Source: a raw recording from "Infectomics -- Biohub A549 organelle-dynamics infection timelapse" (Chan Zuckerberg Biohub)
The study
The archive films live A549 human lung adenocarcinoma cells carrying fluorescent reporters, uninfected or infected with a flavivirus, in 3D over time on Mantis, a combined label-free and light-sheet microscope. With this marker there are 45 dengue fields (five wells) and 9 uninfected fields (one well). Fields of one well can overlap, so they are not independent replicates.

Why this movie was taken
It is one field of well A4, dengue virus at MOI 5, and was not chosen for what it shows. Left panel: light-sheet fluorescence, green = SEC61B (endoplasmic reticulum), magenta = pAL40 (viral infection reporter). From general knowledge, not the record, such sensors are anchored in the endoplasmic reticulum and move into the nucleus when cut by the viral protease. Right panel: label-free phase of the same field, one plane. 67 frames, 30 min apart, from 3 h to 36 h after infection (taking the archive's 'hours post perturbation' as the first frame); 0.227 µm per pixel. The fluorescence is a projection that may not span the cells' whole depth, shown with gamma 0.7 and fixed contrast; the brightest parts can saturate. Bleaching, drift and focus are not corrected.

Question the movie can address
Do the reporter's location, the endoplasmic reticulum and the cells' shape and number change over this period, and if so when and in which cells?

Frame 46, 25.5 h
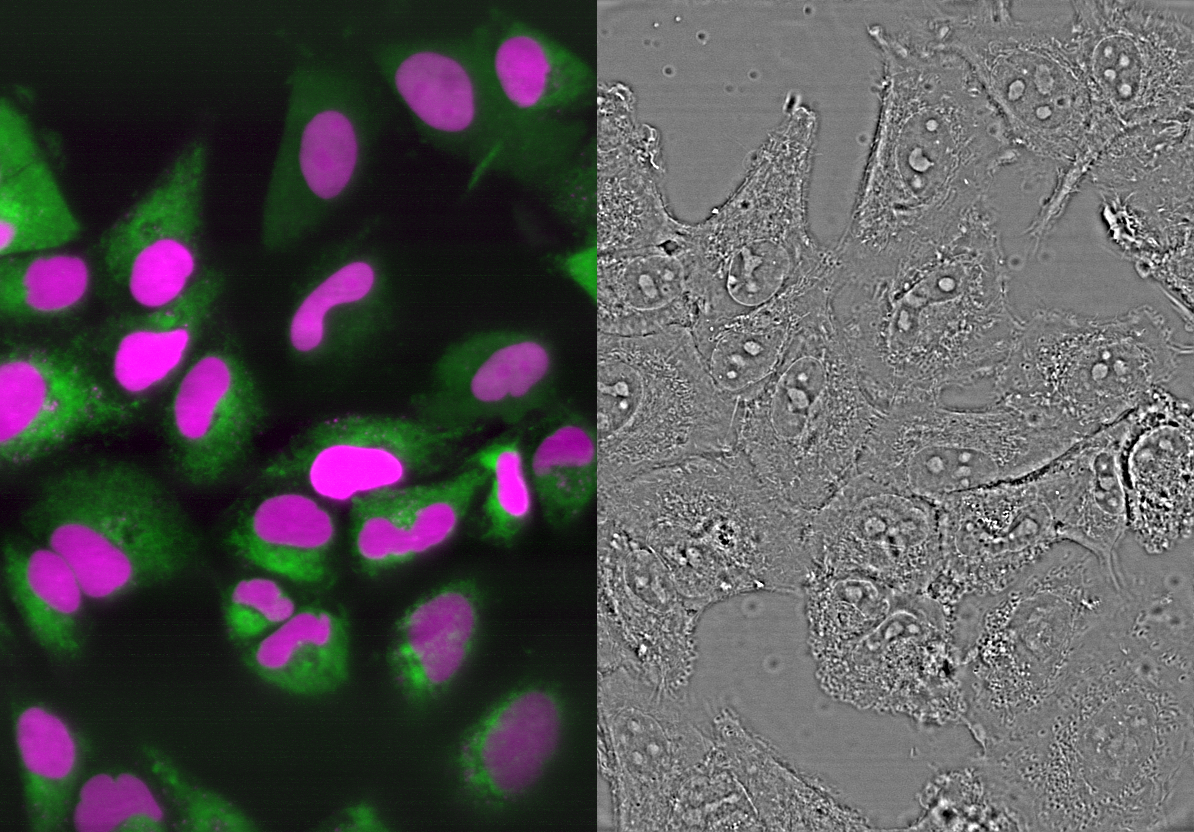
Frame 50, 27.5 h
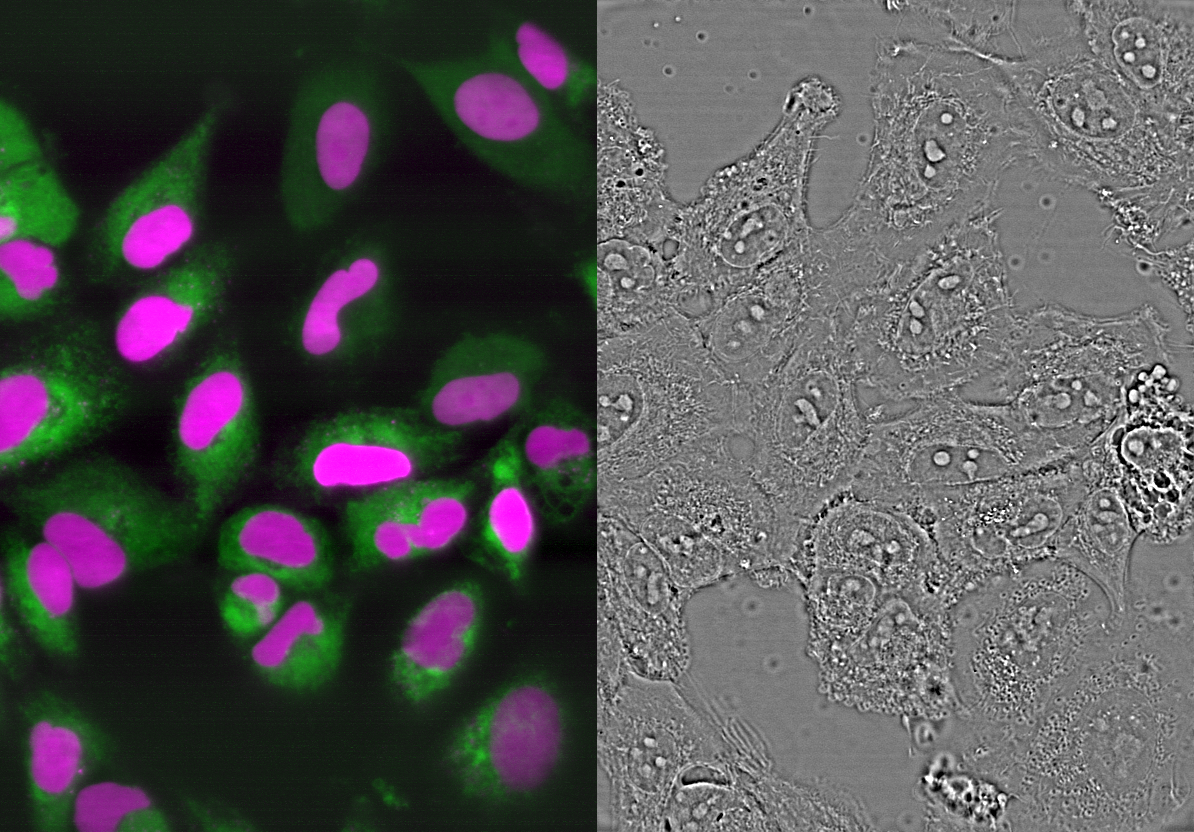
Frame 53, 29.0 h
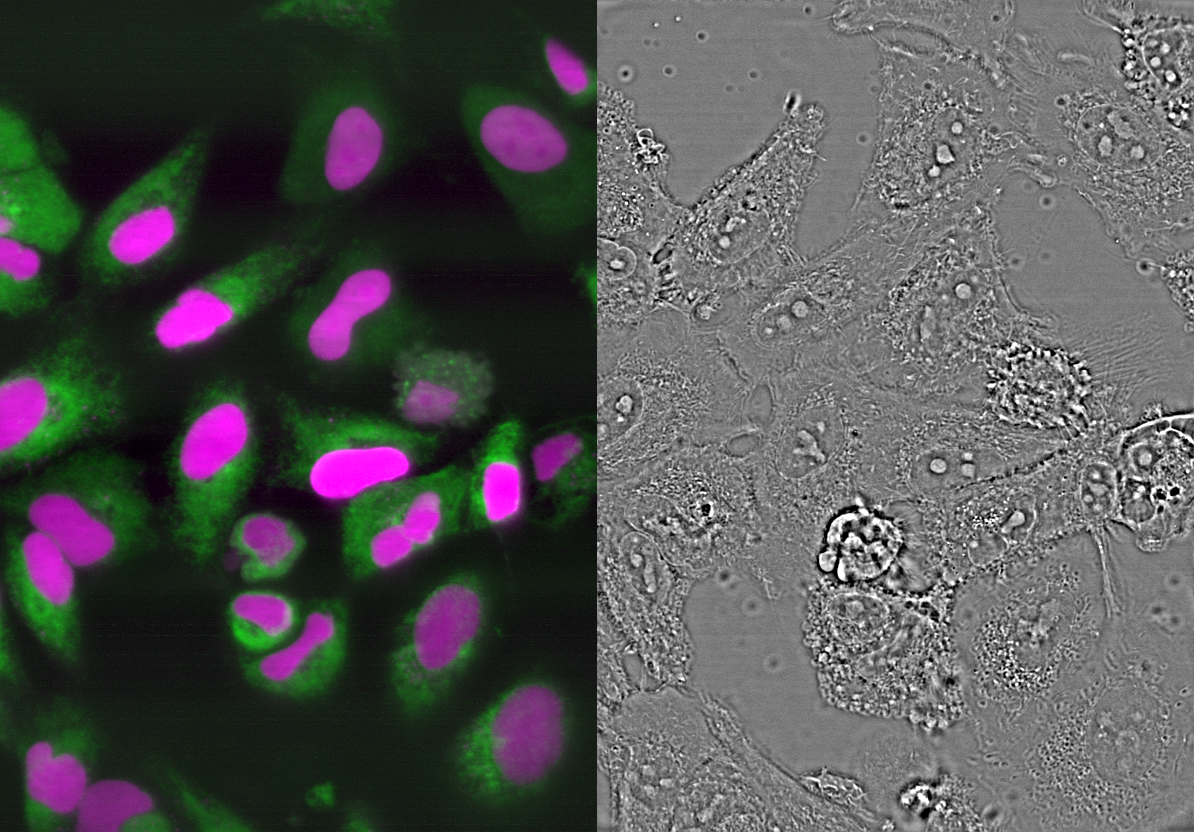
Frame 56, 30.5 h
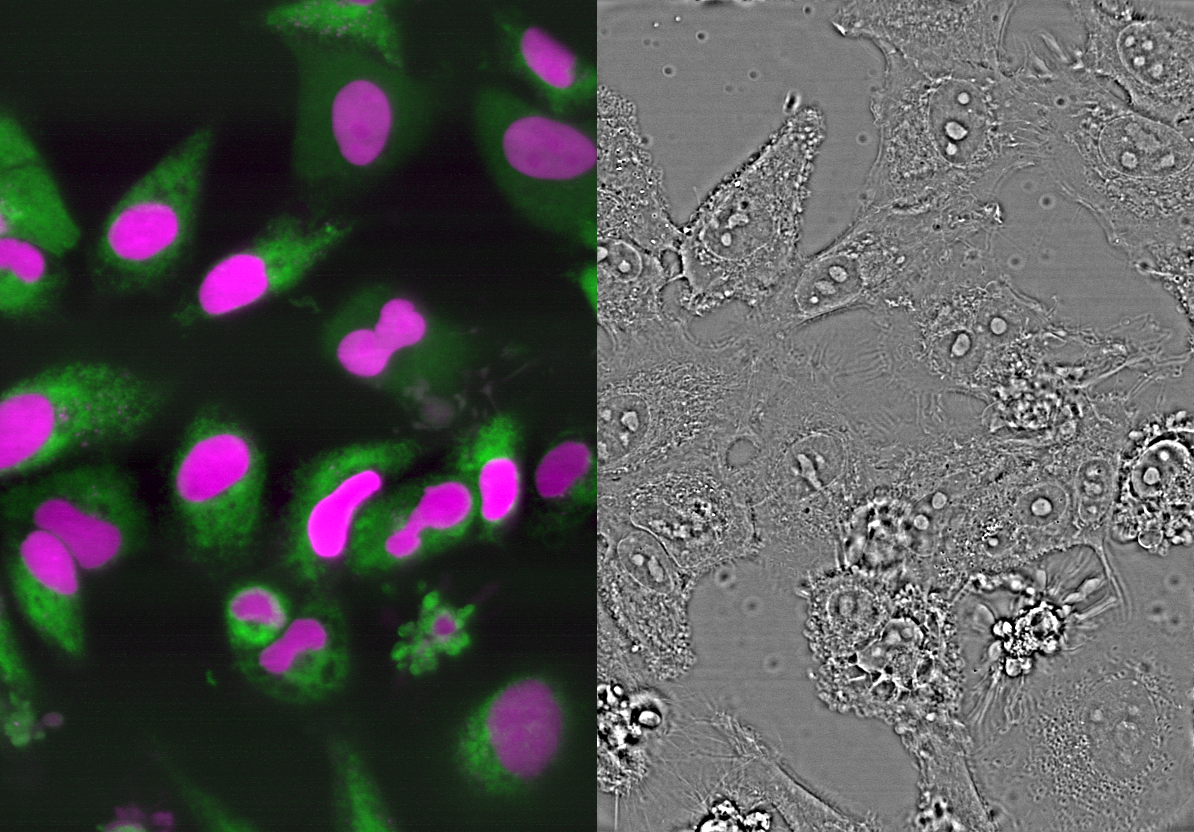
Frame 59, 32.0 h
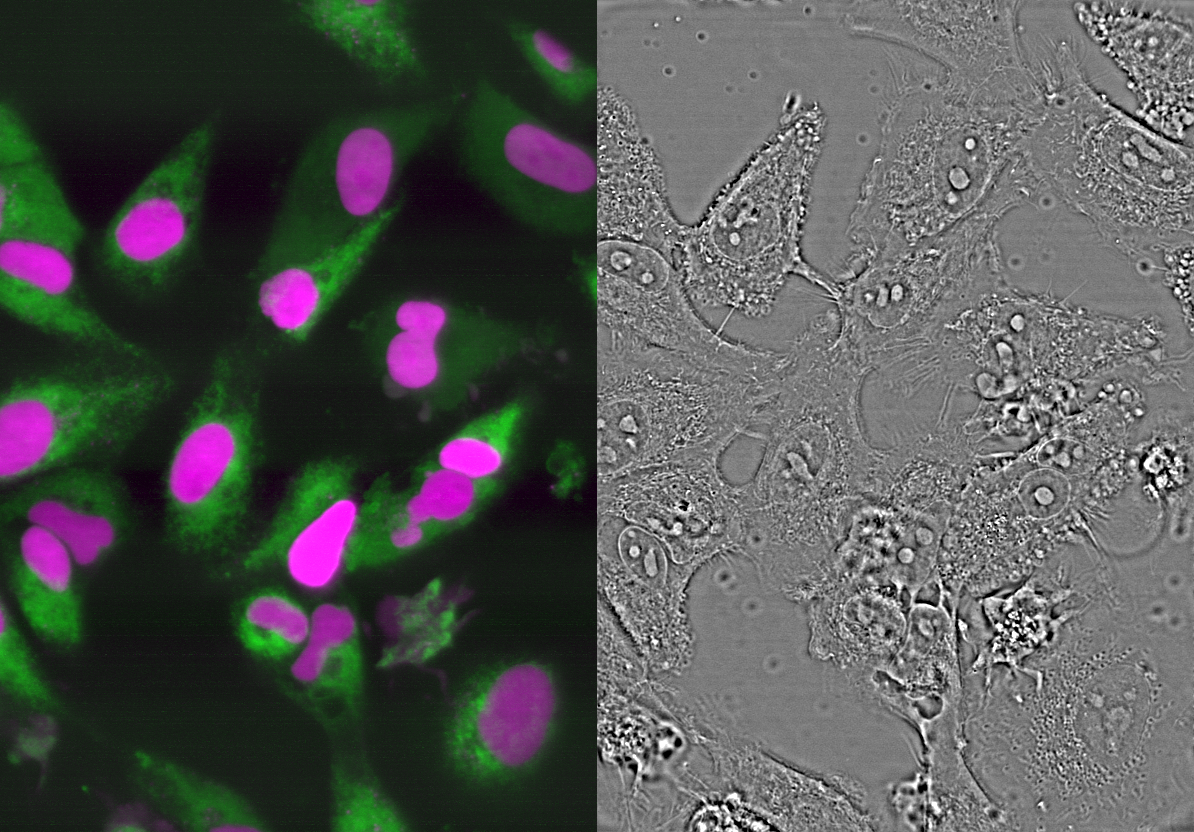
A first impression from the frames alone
Deaths bunch more tightly in time than reporter release did. Seen: about six cells collapse between 29 and 31.5 h, after no clear death since 20 h, and only one further probable death follows by 36 h. Their lineages started nuclear filling anywhere from about 6 h to after 16 h. Inference: if a cell-autonomous count from protease onset set death, the spread of about 10 h should persist. A shared clock (time since inoculation, an accumulating secreted factor, loss of a short-lived survival factor) or a field-wide disturbance would compress it. Early and late responders dying together is not explained by protease timing alone.

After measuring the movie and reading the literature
A small death burst, not a shared clock
Six cells in one dengue-infected field collapse within about two hours, but two other deaths there come 11 hours earlier and 4 hours later, and only one of four other infected wells shows the same burst, so a shared death clock is not shown.

First, what was not tested: no death factor was measured or blocked, deaths were called by eye and unblinded, 5 of 45 dengue fields were seen, and release was timed per cell in one field only.

Dengue-infected A549 cells in this field release the reporter into their nuclei mostly from 7 to 10 h, and some later die by rounding and blebbing. The first reader noticed about six deaths between 29 and 31.5 h and argued that they are more synchronous than reporter release, so something other than each cell's own infection clock must act.

The collapses are real: six of the eight deaths I called in the field. Two cells go at 29.0 h, three at 30.0 h and one at 31.0 h. The last had rounded and filled with vacuoles by 25.5 h, so it joins the burst only if the final shrinkage is timed. The two bottom-left cells are neighbours. The other deaths are at 18.0 h and, probably, 35 h.

The comparison with release does not hold up. In seven of the eight dying lineages release has an SD of 2.9 h and death 5.2 h. That depends on the deaths at 18 and 35 h. The five inside the window do look tighter in death (0.8 versus 3.5 h), but through one late releaser; without it the two are equal. Against me, that cell's surviving sister released only at about 22.5 h; adding traced survivors brings the release SD to about 5 h, near the death SD. So neither is clearly tighter.

Does the hour repeat? In B4 all four deaths fall in 29-31 h; in B2 none of five, A3 one of three, B3 three of nine. Six of eight in one window has P=0.0018 under a uniform hazard and 0.012 under a rising one; allowing for five fields, 0.012 and 0.045. In the other four fields 8 of 21 deaths fall in those hours (P=0.003 uniform, 0.019 rising), but without B4 it is 4 of 17 (P=0.34). One uninfected field shows no deaths in the frames viewed. Background steps occur near 9.5, 18.5 and 33.5 h in every field, not at 29 h.

The plain reading, inferred, is death with a late-rising, cell-variable hazard plus small-number bunching. Lags of 8.5-25 h argue against a strict count from protease onset. A shared late signal remains possible at about 15%. Reporter release from about 8 h is published for a similar sensor (PMC9640912), and dengue-linked stress and death are established (PMC2045667).

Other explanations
1) Shared clock, secreted factor or loss of a survival factor peaking near 29-31 h: about 15%. For: A4 and B4 agree on the hour (10 of their 12 deaths). Against: B2, A3 and B3 have 4 of 17. Needed tests not possible here: blinded calls in all 45 fields, medium transfer, ligand or caspase blockade.
2) Local coupling between neighbours or sisters: about 12%. For: the adjacent bottom-left pair in A4 die in one interval; in B4 a cell touching a dead one dies 2 h later. Against: other A4 burst cells lie 33-124 µm apart.
3) Stage, focus, light or medium disturbance at 29 h: about 3%. Against: no intensity step then, and no deaths in the uninfected field. A medium event in dengue wells only is not excluded.
4) A fixed count from protease onset as sole cause: about 2%. Lags run 8.5-25 h, coarsely timed.

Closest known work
PMC9640912 (opened, passages read) is nearest: an ER-anchored dengue protease reporter with an ER marker, live imaged. Same: translocation from about 8 h, half-maximum about 14 h on average. Differs: U2OS cells, a 20 h movie; the passages returned give no death timing.
PMC2045667 (opened, passages read): dengue in A549 activates the unfolded protein response; discusses death after prolonged stress and cites dengue-induced apoptosis. Same cell line, and dengue virus; no single-cell death timing in the passages returned.
PMC7810730 (seen in search only): clustered rapid apoptosis in mosquito midgut within 2 h of dengue infection; other host and timescale.
PMC7150866 (seen in search only): interferon-dependent bystander apoptosis with La Crosse virus.
Left as new: only per-cell release-to-death lags in seven A549 lineages, too few to be a finding.

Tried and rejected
Automatic phase-texture area as a death count: it finds the visible deaths but also mitoses and vacuolated live cells, so it was a guide only; late on it rises in all five dengue fields and stays at or below 2.6% in the uninfected one. The 33.5 h fluorescence drop is common to all fields and was rejected as a cause.
Could the data form have made this? Collapse is seen in phase (one plane) and fluorescence alike, so the projection did not create it. Half-hour sampling rounds every time. The projection mixes cytoplasm into the nuclear ratio, bright nuclei saturate and dim cells are blurred, so release times are coarse (the threshold of 2 is arbitrary). Deaths in dense regions and at edges may be missed. Not run: blinded calls, the other 40 dengue fields, per-cell release in other wells.

